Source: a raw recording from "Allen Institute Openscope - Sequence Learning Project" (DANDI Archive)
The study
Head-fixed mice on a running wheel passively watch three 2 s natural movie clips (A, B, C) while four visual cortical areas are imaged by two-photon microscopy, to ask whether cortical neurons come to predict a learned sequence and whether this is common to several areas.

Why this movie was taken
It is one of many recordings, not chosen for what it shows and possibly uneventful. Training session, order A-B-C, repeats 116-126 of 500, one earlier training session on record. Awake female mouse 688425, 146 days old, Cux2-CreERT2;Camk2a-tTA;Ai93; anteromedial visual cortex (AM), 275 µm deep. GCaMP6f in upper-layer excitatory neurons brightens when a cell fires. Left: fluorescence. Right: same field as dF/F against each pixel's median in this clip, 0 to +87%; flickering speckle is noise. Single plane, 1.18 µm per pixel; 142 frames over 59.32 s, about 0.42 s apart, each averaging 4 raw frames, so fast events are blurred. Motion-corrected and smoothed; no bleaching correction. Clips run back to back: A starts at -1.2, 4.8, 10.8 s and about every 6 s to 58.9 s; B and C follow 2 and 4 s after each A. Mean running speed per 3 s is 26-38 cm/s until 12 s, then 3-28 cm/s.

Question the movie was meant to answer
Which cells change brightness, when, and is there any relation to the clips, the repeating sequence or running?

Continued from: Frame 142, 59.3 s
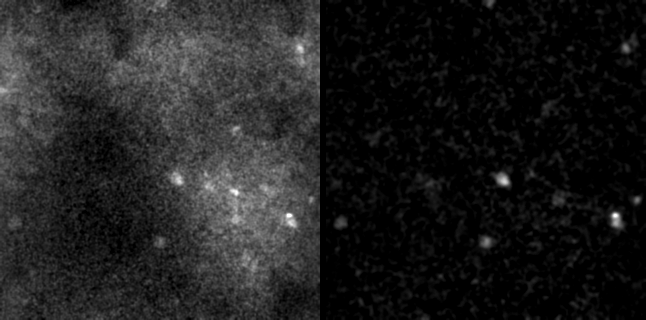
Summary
Upper-layer excitatory neurons in AM turn visual and behavioural input into short spike bursts, and each burst loads the cell with calcium that GCaMP6f reports until it is pumped out. Over about ten A-B-C cycles, the population fired sparsely and kept changing membership. Thin processes lit up near somata early on (0.4-0.8 s), probably dendrites. A cluster soma fired from late A into B in two cycles (0.8-8.0 s), fell silent, and fired again in B at 31.5-32.4 s. Beneath this turnover a few cells kept returning to one moment of a clip: a cluster cell 0.3-0.6 s into A (17.2, 23.1, 29.4, 41.2 s), an edge cell 0.4-0.8 s into B (25.7, 37.4, 43.3, 49.6, 55.5 s; also in A at 47.1 and 53.4 s), and a late-B cell with one or two partners (2.1, 8.0, 20.2, 44.2 s). A soma at the dark zone's margin fired in bursts from 36.6 s onward, at several clip boundaries. The largest group was active at 49.6 s, in B. Some bursts ended within a frame or two; others lasted a second or more, implying continued firing.

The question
The movie answers partly. Several cells relate to particular clip content, unreliably: each responded in about half or fewer of the repeats, and across only ten cycles the early-A, early-B and late-B patterns exceed chance when cycles are shuffled (p about 0.001 or below, picked from 13 testable cells). Prediction is not needed to explain them. In the same mouse and plane four days earlier, before sequence training and with clips in random order, a cell at the position of a late-B partner fired late in 9 of 11 complete B clips whatever came before, and one at the position of the early-A cell responded in all five A clips and some B clips, but not to grey. Clip content is therefore sufficient, assuming position identifies the cells. The margin soma is different: its rises at 36.6 and 42.5 s began just before B, at 46.7 and 52.2 s before A, and at 49.2 s after B; it was flat at 56.4 s, so no single onset drives it. Running explains little: the largest group came at about 3 cm/s, and activity tended, weakly, to be higher when the mouse was slower (borderline, depends on threshold). That direction agrees with the net negative running correlation reported for AM [PMC8967903].

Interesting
First, haze around the margin soma usually rose and fell with it (43.3-53.9 s), but was absent at 59.3 s when a soma about 12 µm away fired. It could be the first neuron's dendrites or shared local input; the two somata are probably different cells (moderate confidence). Volumetric imaging with sparse labelling would test this.

Second, two somata in and near the cluster stay visible at rest yet show no clear transient in the whole clip. They may express much sensor and fire little, or fire tonically, which a median baseline would hide (low confidence on which). Targeted recording and nuclear-filling checks would help.

Third, the late-B cells were active here and in the random-order recording, both with running, but silent in an ordered session the day before, when the mouse stood still. State may gate whether clip content reaches these cells, or responses may drift between days (low confidence). All 500 repeats, sorted by running and pupil, plus shuffled clips in the same session, could separate these. No lateral shift was found, and background structure changed very little, so depth shifts are unlikely to explain the main events.

